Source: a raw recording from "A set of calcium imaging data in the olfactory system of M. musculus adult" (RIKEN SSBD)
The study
The authors use in vivo two-photon GCaMP imaging in adult mice at several stages of the olfactory system (sensory neuron cell bodies, their axon terminals in glomeruli, mitral/tufted cell dendrites and cell bodies), comparing activity during nasal airflow and during odors.

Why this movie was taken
It is one trial (field anterior2, trial 2, rate 200, probably mL/min) of a series repeating airflow at rates such as 100, 200 and 300. It shows mitral/tufted cell dendrites in olfactory bulb glomeruli; the GCaMP variant is not recorded. Both panels show the same 509 x 509 µm field. Left: fluorescence (gray, gamma 0.8, lightly smoothed). Right: dF/F against the mean of 0-9 s, 4 µm blur: black no change, red +30%, yellow +80%, white +150% or more, blue -25%, cyan -50%. 104 frames, 0.429 s apart, each a 3-frame running mean, 0.0-44.2 s from recording start. Stimulus times are not recorded; onset near 13 s is only an estimate for the series, and the end is unknown. No motion or bleaching correction, and detector offset is not subtracted. Sniffs cannot be resolved; fast flicker or banding may be aliasing. Structures are not labelled in the frames.

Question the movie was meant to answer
Does the calcium signal in mitral/tufted dendrites change during nasal airflow at this rate, and if so where, when and in which direction?

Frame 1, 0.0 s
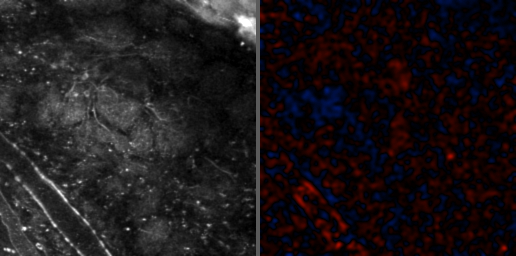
Mitral and tufted cells, the output neurons of the olfactory bulb, each send an apical dendrite into a glomerulus, where its tuft receives glutamate from sensory axons that share one receptor type. GCaMP in these tufts reports calcium entering through synaptic receptors and voltage-gated channels, so each glomerulus acts as a readout of one input channel. From other work, many sensory neurons also respond to the mechanical force of airflow, while periglomerular and short-axon cells release GABA (some also dopamine) that can suppress neighbouring glomeruli. Airflow could therefore excite some tufts and silence others, and this trial tests which occurs at this rate.

The tufts are at rest before the estimated onset. Dense dendritic neuropil forms a cluster of rounded, faintly glowing glomeruli, with fine processes, probably dendrites, running between and into them. Calcium departs little from the baseline average: part of this cluster sits slightly below it and two neighbouring patches slightly above. Because these patches are glomerulus-sized, they probably reflect ongoing, breathing- or network-driven activity, whereas the scattered speckle is mostly noise. The dark channels with bright walls are probably blood vessels, and the rise along one is more likely slight tissue movement than neuronal calcium.

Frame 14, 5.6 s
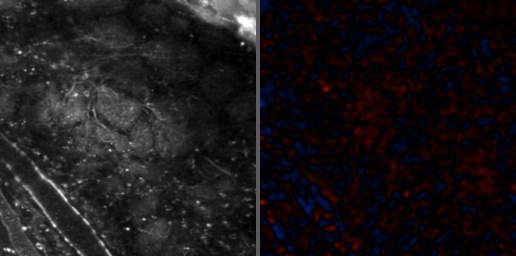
The tufts are still at rest: no glomerulus gains or loses calcium lastingly, and the weak excursions around baseline reverse within a second or two. These excursions nevertheless respect glomerular borders. A central glomerulus dips near 2.6 s while its neighbours barely change, and the isolated glomerulus far from the cluster sits slightly low around 1-2 s, is slightly raised at 4.7 s and is back near baseline by 5.6 s.

Whole tufts shifting together suggests shared input rather than detector noise. In other studies, sister mitral and tufted dendrites are coupled by gap junctions and glutamate spillover, so spontaneous or breathing-driven sensory input could probably move them as a unit. Breathing rhythm itself cannot be read here, since sampling may alias it. Paired rises and falls along the vessel walls support the earlier reading of slight tissue movement. An airflow response must therefore outlast or exceed this resting fluctuation.

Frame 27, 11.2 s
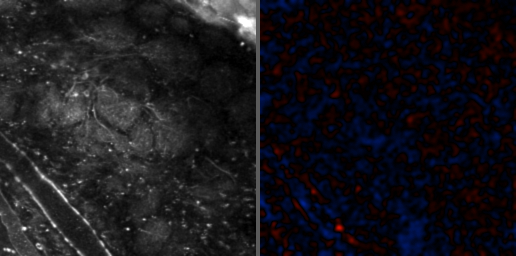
The tufts remain in their resting, fluctuating state, with no sustained airflow response, as expected if the stimulus starts near 13 s. Small calcium changes move from one glomerulus to another: the central glomerulus is slightly raised at 5.6 s, then the adjoining glomeruli on the far side of the cluster at 6.4-7.3 s. By 8.6 s much of the cluster and the surrounding neuropil sits slightly below baseline. Afterwards the dips become more local, including one side of the cluster at 10.3 s and, most clearly, the whole isolated glomerulus at 11.2 s.

The staggered changes suggest that each glomerulus partly follows its own sensory input. The broad dip could reflect a shared fall in breathing-driven drive or wider inhibition, but slight focus drift or bleaching would look similar. The isolated glomerulus's dip is probably a lull in excitation or local GABAergic inhibition; its persistence is untested. The paired changes along the vessel walls still fit tissue movement.

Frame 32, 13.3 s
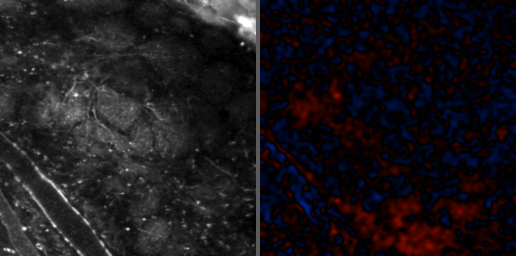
Calcium starts to rise in tufts at one end of the field, the first change that looks like the start of an airflow response. Between 12.9 and 13.3 s, the isolated glomerulus goes from near baseline to about 8% above it and the neuropil around it to about 5%, while the central glomerulus and nearly all of the cluster do not change. Glutamate from flow-sensitive sensory axons depolarising the tufts is the likely cause; in other work, airflow drives sensory axons in about half of all glomeruli and mitral cell dendrites in about 80% (review of earlier studies in PMC13116878). The spread beyond the isolated glomerulus could come from neighbouring, dimmer glomeruli, dendrites crossing between them or out-of-focus light.

The order does not show that these tufts respond first: the scan appears to reach this end of the field last in each frame, and in other trials of the same field the response begins at a different scan line. The running mean also carries the onset back by about one frame. The glomerulus on the near-vessel side of the cluster was already raised by about 5-7% from 12.4 s, which may be spontaneous. The isolated glomerulus's earlier dip had faded by 12.0 s, making it a brief lull. Persistence is still untested.

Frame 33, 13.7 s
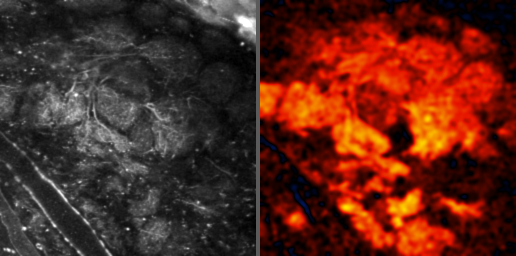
The airflow response now recruits most of the field: within one frame, calcium rises across nearly all the tufts, roughly 20-60% above baseline in most glomeruli. Synchronised glutamate release from many sensory axons, probably flow-sensitive ones, would explain this speed and breadth, with dendritic spikes and voltage-gated calcium entry amplifying it. Apical dendrite trunks entering the cluster also brighten, so calcium rises outside the tufts too. The running mean understates the jump.

Recruitment is uneven. Far-side tufts rise by about 60%, the central glomerulus by about 20%, and the small glomerulus between them stays within a few percent of baseline with a sharp border. That gap argues against a focus or illumination change, as do the unraised vessels. The small glomerulus may lack flow-sensitive input, receive it late or be held by local inhibition, but it shows no clear suppression.

The far side's quiet at 13.3 s therefore does not show a slower or absent response: the scan had probably passed those tufts before the stimulus took effect. Around the isolated glomerulus, the diffuse rise resolves into discrete patches, supporting recruitment of dimmer neighbours.

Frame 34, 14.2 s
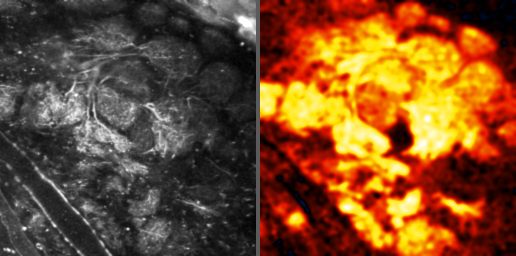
The airflow response keeps building in the tufts already recruited, with calcium in most glomeruli now about 60-120% above baseline, well beyond the resting fluctuations. Continued glutamate release onto the tufts, probably with gap-junction coupling and dendritic spikes, could sustain this climb, though GCaMP's own rise time and the running mean would also stretch an abrupt calcium entry into such a ramp. The apical trunks now match many tufts, which fits spikes spreading along the dendrites, and small dim glomeruli at the cluster's outer edge also become clearly active.

The central glomerulus climbs from about 20% to nearly 50%, growing by about the same factor as the broad group beside it (30% to 75%). Its response is therefore smaller than its neighbours' rather than much later. The small glomerulus next to it stays near baseline. Its resting fluorescence shows that it contains indicator, so weaker or later flow-sensitive input, or inhibition balancing excitation, is more likely than missing label. It shows no clear suppression, and the vessels remain largely unraised.

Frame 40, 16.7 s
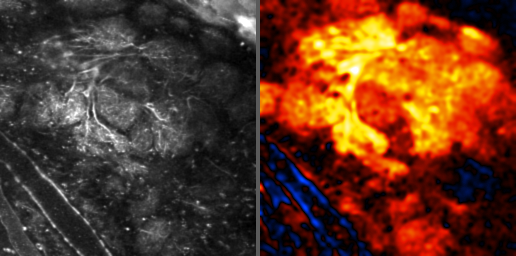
The airflow response peaks and then partly decays. Calcium in the strongest tufts and trunks reaches roughly 120-150% above baseline at 14.6-15.0 s, then falls. Reduced or adapting sensory glutamate release, GABAergic feedback or the end of the airflow could each explain this decline; indicator kinetics smooth it. The central glomerulus peaks too, at about 70%, and halves to about 37% by 16.7 s.

The decay is uneven. Apical trunks and the tufts they enter stay strongly raised, probably through continuing input or slow calcium clearance. The isolated glomerulus keeps a modest 30%, while most of its dimmer neighbours approach baseline.

The small glomerulus beside the central one was not a non-responder. It reaches half its rise only near 14.8 s, almost 1 s after its neighbours, peaks near 37% at 15.4-15.9 s while they already decline, then halves to about 19%. It also lags in other trials of this field, so delayed input or early inhibition of this channel is likely.

The large vessel's walls begin to move apart, by about 2 µm at 16.7 s, so the signal loss along and inside them is probably dilation. A dim neuropil zone also dips about 4%; suppression there remains unproven.

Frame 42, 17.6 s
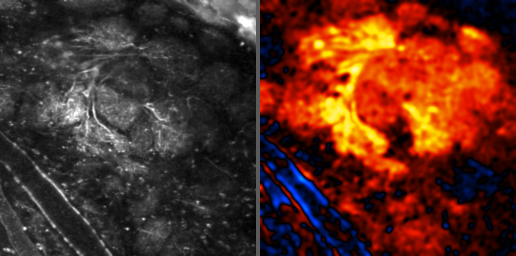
The airflow response keeps decaying overall, but tufts now lie at different levels. Calcium in the broad group of glomeruli beyond the central one falls from roughly 55% to 40% above baseline, while the apical trunks, the tufts they feed and part of the far-side cluster hold near 70-105%, and the tufts where the trunks enter on the near-vessel side rise again from about 85% to 95%. Indicator decay alone would not raise calcium again, so sensory input is probably still arriving, with unequal strength or unequal GABAergic inhibition between glomeruli; slower calcium clearance in the trunks is also possible.

The central glomerulus barely changes at about 35%. Its small neighbour falls to a few percent above baseline without clear suppression, so its response was late, weak and brief. The isolated glomerulus fades further.

The large vessel's interior sinks further while thin rises flank both walls on their outer sides. Both walls have moved outward, about 3 µm further apart than at rest in a vessel roughly 47 µm wide, which is widening rather than a sideways shift. In other studies, activity-driven dilation follows within seconds. The dim neuropil dip persists without deepening, its cause unresolved.

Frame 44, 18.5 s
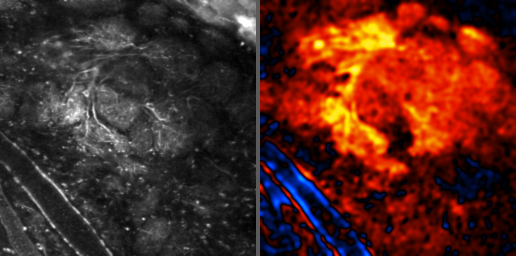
The tufts that had held out are now giving up calcium too. The near-vessel tufts slip from roughly 95% to just under 80% above baseline, and the strongly raised tuft group beyond the small glomerulus falls faster, from about 70% to 50%, mostly after 18.0 s. The broad group around it eases to about 35%, and the isolated glomerulus to about 13%. Sensory drive is therefore probably waning or adapting, though airflow ending earlier, with slow dendritic clearance, would look similar.

One trunk-rich tuft farther from the large vessel stays near 75%, and two small glomeruli at the outer edge stop falling or rise slightly against the trend. Such divergence does not fit uniform indicator decay, so input or inhibition differs between glomeruli; part of it may also be a fast rhythm sampled at different moments by the slow scan. The central glomerulus eases to about 25%, and its small neighbour sits just above baseline.

In the large vessel, the loss is strongest just inside each wall, with the mid-lumen near baseline. The walls now stand about 4 µm further apart than at rest, so dilation explains this better than a darkening lumen. The dim neuropil dip persists.

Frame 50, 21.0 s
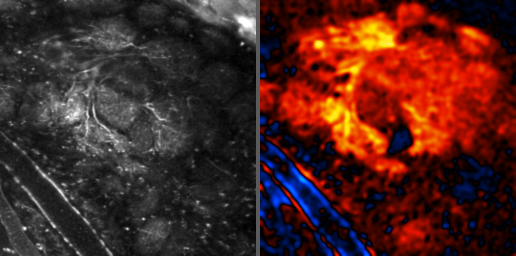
Airflow holds most tufts raised, and a slow ripple now runs through them. The near-vessel trunk tufts fall to about 60% at 19.3 s and recover to 75% by 20.6 s, the broad group crests near 40% at about 20 s, and other tufts crest slightly earlier or later. The crest appears to move across the field in scan order, and the ripple recurs with a period close to 3 s in other trials of this field but is almost absent at rest. A rhythm near 2 Hz, just slower than the frame rate, would look like this, so these rebounds probably report breathing or pulsed airflow modulating the input rather than separate events in each tuft. They also suggest that sensory input continues and weaken the idea that airflow had simply ended.

The small glomerulus beside the central one crosses baseline at about 19.5 s and sits 6-7% below it by 21.0 s, filling its area up to the border. Local GABAergic inhibition outlasting its weak excitation, or lost input, could explain this, but the dip is as small as resting ones and is lacking in the other trials at this rate. The dim neuropil zone, about 3% low since 16.7 s, is at least as good a candidate for suppression. The central glomerulus slips to about 17%. The large vessel was widest near 18.9 s, by about 4.5 µm, and begins to narrow.

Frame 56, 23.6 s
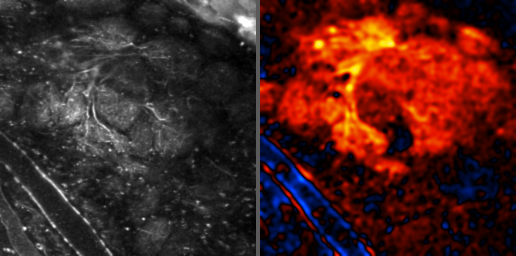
Most recruited tufts have settled onto a plateau on which the slow ripple still rides. The broad group holds near 30-35% above baseline and the trunk-rich tuft near 60-70%. Calcium held this long, while still following a rhythm, reflects continuing, partly adapted sensory input better than slow dendritic clearance alone.

The brightest near-vessel tuft falls from about 70% to 42% by 22.3 s and rises back to 53% at 23.2 s, another cycle of the ripple rather than a lasting loss. The isolated glomerulus drops from about 25% to 9% over the same time, so its regained rise was brief.

The small glomerulus beside the central one stays about 5% below baseline until 22.3 s, then drifts back to about 2% below by 23.6 s. At 3-4 s this dip outlasts the resting ones but is no deeper, so suppression there remains weak. Its recovery while its neighbours stay raised suggests local GABAergic inhibition easing or its own input returning. The dim neuropil dip weakens around 22 s, then returns to about 4% below baseline; it is shallow but recurs there in other trials, so mild suppression of that zone is plausible. The large vessel remains widened, by about 3 µm.

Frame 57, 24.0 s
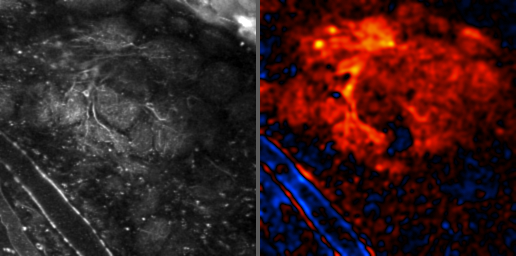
The plateau gives way as calcium falls together across nearly all the recruited tufts. Within one frame, the broad group drops from about 30% to 20% above baseline, and the near-vessel tufts and the trunks feeding them also decline, though the trunks still stand out at roughly 40-60%. A shared fall after several seconds of rippling suggests that common drive has dropped, probably because sensory glutamate release is weakening or airflow has ended. A brief fluctuation or wider inhibition remains possible until the fall proves lasting. The most raised structures generally lose most, while the dim neuropil and vessel pattern barely change, so a uniform brightness loss is less likely.

The central glomerulus slips to about 10%. Its small neighbour is again slightly below baseline across most of its area. The small outer-edge glomerulus falls with the rest, from nearly 60% to 40% at its brightest part. The exceptions are compact bodies about 15-20 µm across: one among the outer tufts is still near 80%, and another at a trunk branch edges up from 57% to 61% while its trunk declines. They look like cell bodies, so somatic calcium is lagging behind, or departing from, that of the tufts.

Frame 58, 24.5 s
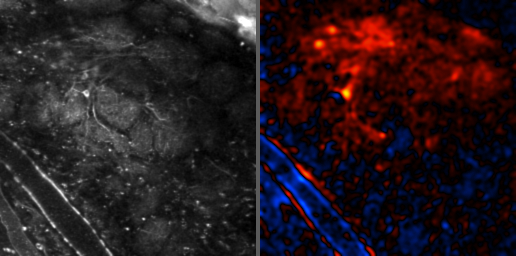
The shared fall proves lasting: calcium in the broad group of tufts halves again to about 10% above baseline, and the trunks lose about half their rise, reaching 20-30%. Trunks clearing this fast weaken the idea that slow dendritic clearance held up the plateau. Continuing sensory input probably sustained it and has now largely stopped, most simply because airflow ended around 23.5-24 s, although strong adaptation or wider inhibition could look similar.

The outermost tufts keep the most calcium, about 25-30%, but the scan appears to sample them earliest in each frame, which alone could make them look up to 0.4 s late. The compact body among them falls to about 60%. The central glomerulus nears baseline, while its small neighbour stays about 5% below it and the dip reaches past its border. The isolated glomerulus and surrounding neuropil slip slightly below baseline too, possibly from lost breathing-driven input, inhibition or slight focus drift.

The bright spot at the trunk branch goes the other way, rising from about 57% at 23.6 s to 70% as its trunk fades. It is the size of a cell body and the field has shifted by less than half a micrometre, so this is probably a juxtaglomerular cell gaining calcium as airflow stops, rather than displacement.

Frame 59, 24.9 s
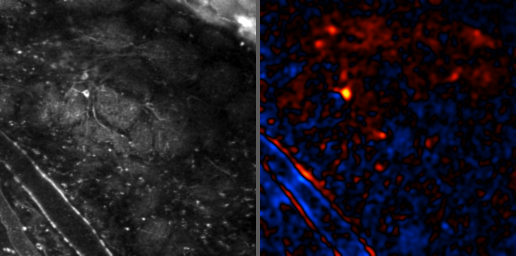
The airflow response has nearly ended in most tufts. About 1.3 s after the plateau broke, calcium in the broad group is within a few percent of baseline, and the apical trunks have lost nearly all their remaining rise. Tufts and trunks returning together this fast fits sensory glutamate release stopping, with the remaining decline set largely by calcium clearance and indicator kinetics. The small outer-edge glomerulus keeps about 15-20%, perhaps because its input or clearance lasts longer, and two compact, cell-sized bodies among the outer tufts fade to 30-40%.

The dip in the small glomerulus beside the central one, now about 9% below baseline, extends weakly across adjoining tufts and the neuropil around the isolated glomerulus, itself about 7% low. In the other trials of this field the isolated glomerulus also undershoots at this time, so this is probably an after-effect of airflow, such as lingering GABAergic inhibition or reduced input, rather than bleaching.

The cell body at the trunk branch keeps gaining calcium, to about 80%, while its trunk fades. It therefore follows its own time course, as an offset-responding juxtaglomerular cell would; cells of that kind are known from odor studies (PMC3578271).

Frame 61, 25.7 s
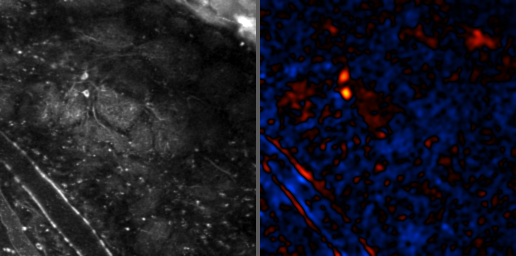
The airflow response is now over in most tufts: calcium in the broad group slides from slightly above baseline to slightly below it, mostly by 25.3 s. One small outer-edge glomerulus still holds about 15-25%, so its input or clearance outlasts the rest. The central glomerulus stays within a few percent of baseline, faintly above it while adjoining tufts and the isolated glomerulus sit low; this is still inside the resting range.

Cell bodies now carry the clearest signals. The body at the trunk branch passes its maximum near 25 s and falls from about 80% to 67%, while a second compact body beside it climbs from about 20% to nearly 40%. Both look like juxtaglomerular cell bodies, perhaps external tufted cells, gaining calcium one after the other as the tufts fall silent. The same succession occurs in other trials at this rate, so it is a response to the end of airflow, probably release from inhibition or a rebound in firing, rather than displacement or focus drift.

The large vessel is narrowing again: its walls are still about 1.6 µm further apart than at rest, down from about 2.6 µm a second earlier.

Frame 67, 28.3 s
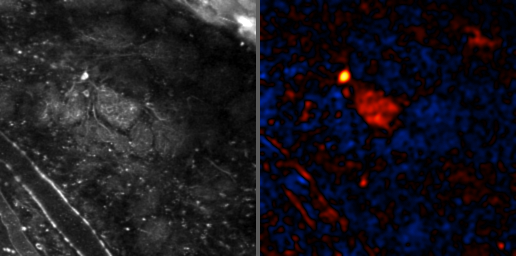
The central glomerulus now mounts its own late calcium rise, after the airflow response has faded elsewhere. Its tufts stay within about 5% of baseline until 27.0 s, then climb to about 15% by 27.5 s and 20% by 28.3 s. This exceeds the resting range and matches their airflow plateau. The rise fills the glomerulus while adjoining tufts stay at or slightly below baseline. It recurs in the other trials at this rate, so it is a delayed consequence of airflow ending rather than a chance spontaneous event. Release from GABAergic inhibition or rebound firing in this channel could explain it.

The two juxtaglomerular cell bodies keep their order: the second climbs to about 80-100%, starting about 2 s before the glomerulus, while the first falls to about 20%. In other studies, some juxtaglomerular cells respond at odor offset (PMC3578271), and external tufted cells burst and can drive their glomerulus. The second cell may do so here, but its connection is unseen.

The large vessel is back to its resting width, so the dilation has reversed within about 4 s of the plateau's end.

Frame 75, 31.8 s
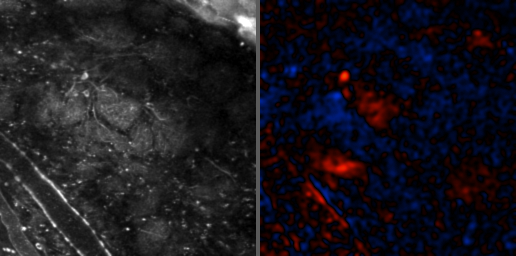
The after-activity shifts from one structure to another. The central glomerulus holds near 16-19% until 30.9 s, then slips to about 11%. The second juxtaglomerular cell stays high until about 30 s, then falls to about 35%. Having led both the rise and the decline, it may be driving or sharing input with this glomerulus, though the connection remains unseen.

A dim neuropil patch between the cluster and the large vessel climbs from below 10% at 28.8 s to about 25% by 31.8 s. At the far edge, the dim zone that sat below baseline during airflow has turned weakly positive, about 4-6%, over a glomerulus-sized area. The near-vessel glomerulus beside the trunks sinks about 10% below baseline from 30.0 s. The two rises recur in other trials of this field at similar times, so they are delayed effects of airflow ending rather than independent spontaneous events. A zone that dips during airflow and rises after it is what inhibition followed by rebound would produce, though the changes are small. Local GABAergic inhibition could also cause the near-vessel dip.

At the vessel's cluster-facing wall, signal is now gained inside and lost outside. That wall lies about 1 µm inward of its resting place while the other is unchanged, suggesting slight narrowing or tissue shift.

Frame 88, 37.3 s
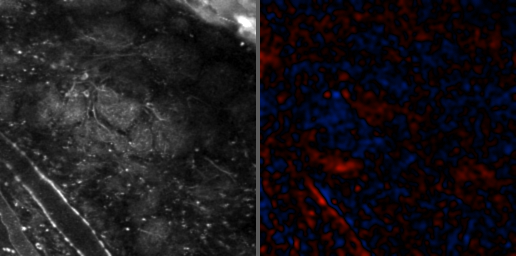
The central glomerulus's late activity fades in steps. Calcium in its tufts stays near 8-12% above baseline until 34.3 s, then drops to about 2% by 35.6 s, and is 5% or less afterwards. The second juxtaglomerular cell falls over the same interval, from about 25% to 10%. This shared timing strengthens the case that the cell drives this glomerulus or shares its input, but does not show which. Direct flow-driven input is an unlikely cause, since the tufts that airflow recruited most strongly stay near or below baseline; rebound firing or slow release from inhibition after airflow is more plausible, because the activity follows airflow in other trials too.

The neuropil patch near the large vessel declines more gradually, to about 15%, so its drive is probably separate. The far-edge zone that dipped during airflow stays weakly raised, by about 4%. The near-vessel glomerulus stays roughly 10% below baseline until about 35 s and is 6% low by 37.3 s. It is shallower in other trials, so lasting inhibition or reduced input is only part of the possible explanation, and bleaching or drift could contribute. The displacement of the cluster-facing vessel wall persists.

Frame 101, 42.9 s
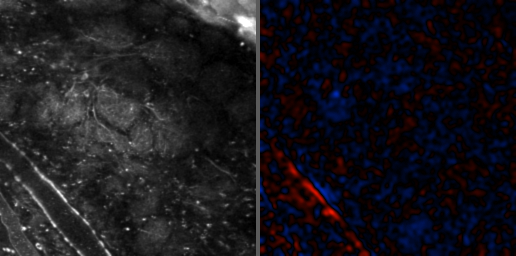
The tufts are returning to a resting-like state. The central glomerulus reaches baseline by 39.1 s, rises faintly to about 5% at 40.3-41.2 s and is back at baseline by 42.1 s. That is about the size of the resting fluctuations, so it may be no more than ordinary spontaneous activity. The second juxtaglomerular cell shows no clear matching rise, but an event this weak says little about whether the cell drives this glomerulus.

The neuropil patch near the large vessel fades almost to baseline, and the far-edge zone is briefly stronger, about 7%, around 38.2 s before fading to baseline by 41.6 s. The after-activity that followed airflow has therefore ended. The near-vessel glomerulus reaches baseline around 40.3-41.2 s, then dips again, so inhibition or reduced input there is at most intermittent. The isolated glomerulus sits about 5-7% low from 39.1 s; a lull in input, inhibition, bleaching or focus drift could explain it.

The vessel's cluster-facing wall remains about 1-1.5 µm inward of its resting place, fitting slight narrowing or tissue shift. No broad airflow response recurs.

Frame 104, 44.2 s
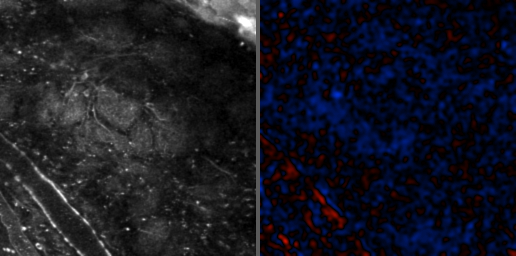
The tufts end the trial in a resting-like state, slightly below their starting calcium. At 42.9 s the loss is mainly in the near-vessel glomerulus and the isolated one, each about 5% low. By 43.8-44.2 s it reaches adjoining tufts of the cluster and much of the neuropil, at 2-3% below baseline on average, with those two glomeruli at 6-8%. A shared fall in input or lingering inhibition could explain this, but so could bleaching or focus drift, and a similar broad dip occurred before airflow. It is therefore weak evidence for suppression.

The displacement signal at the large vessel's cluster-facing wall weakens, so the slight narrowing or tissue shift noted at 42.9 s is partly reversing.

In this trial, the clearest response is excitation: most tufts and trunks gain calcium from about 13.3-13.7 s, peak near 14.6-15 s, hold an uneven, rippling plateau and fall back from about 24 s. Other trials of this field show the same sequence at nearly the same times, so it is evoked rather than spontaneous, although stimulus records would be needed to tie it exactly to airflow. Suppression beside the central glomerulus remains tentative; the far-edge zone, low during airflow and raised after it, is a small but more repeatable candidate.

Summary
Mitral and tufted cells sample one receptor channel through each glomerulus: sensory axons release glutamate onto their tufts, local GABAergic cells restrain them, and GCaMP reports the resulting calcium. At rest (0-12 s), whole glomeruli fluctuated weakly and separately. At 13.3-13.7 s calcium rose across most tufts and their apical trunks, probably through flow-sensitive sensory input amplified by dendritic spikes. It peaked at 14.6-15 s, about 90-150% above baseline in most tufts and about 70% in the central glomerulus; one small glomerulus lagged by almost 1 s. The response then diverged: the isolated glomerulus and its dimmer neighbours largely faded by 16.7 s, while the main cluster held an uneven plateau, strongest in trunks and the tufts they feed. A 3 s ripple on this plateau, ordered along the scan, is probably an aliased rhythm near 2 Hz in breathing or airflow. From 24.0 s the plateau collapsed within about 1.3 s, trunks included, most simply because airflow ended. Afterwards two cell bodies, the central glomerulus (about 20% at 28-31 s) and two dim zones became active in turn. By 44.2 s tufts were resting-like, a few percent below starting calcium.

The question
Largely answered for direction and place. Calcium clearly changes, and the dominant direction is up: most glomeruli and trunks are strongly raised at 14.2 s, still raised across the cluster at 23.6 s, and near baseline by 25.7 s. Size and duration differ between glomeruli. The same sequence recurs in the three other trials at this rate. In one trial each at 100 and 300 the early peak is similar but the plateau is lower and higher, hinting that sustained input depends on rate. The apparent start at one end of the field is scan order, not a true lead. Suppression is small: the small glomerulus beside the central one dips 6-7% at about 20-22 s but not in the other trials at this rate, while a dim zone at the far edge sits about 3% low during airflow and turns positive afterwards, a pattern seen in other trials. Linking the response to airflow still rests on estimated timing; stimulus records and a no-flow control are missing.

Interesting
1. Transient and sustained glomeruli. The isolated glomerulus's neighbours keep about a tenth of their peak during the plateau, the isolated glomerulus about a sixth, the broad cluster about a quarter to a third and trunk-rich tufts about half. Channels may differ in sensory adaptation or inhibition. The difference is clear here, its cause unknown. Test: several rates with repeats, imaging sensory terminals and tufts together, with and without GABA blockers.

2. A sequence after airflow. One probable juxtaglomerular cell peaks near 25 s, a second near 28-29 s, the central glomerulus rises from 27.5 s, and a patch near the large vessel peaks near 32 s. The order recurs in the other trials at this rate and the cell signals are nearly absent in the trial at 100, so this is an offset response, perhaps rebound or release from inhibition. Some juxtaglomerular cells are known to respond to odor offset (PMC3578271). The connections are unseen. Test: vary airflow duration, then silence the second cell.

3. Vessel change. The large vessel widens by about 4.5 µm, roughly 9%, peaking near 19 s and returning by 28 s. Both walls move outward, and the change recurs in every trial examined, smaller at 100 and larger at 300, so neurovascular dilation is well supported, though its trigger is not shown. Test: plasma dye and diameter measurements with neuronal or glial signalling blocked.

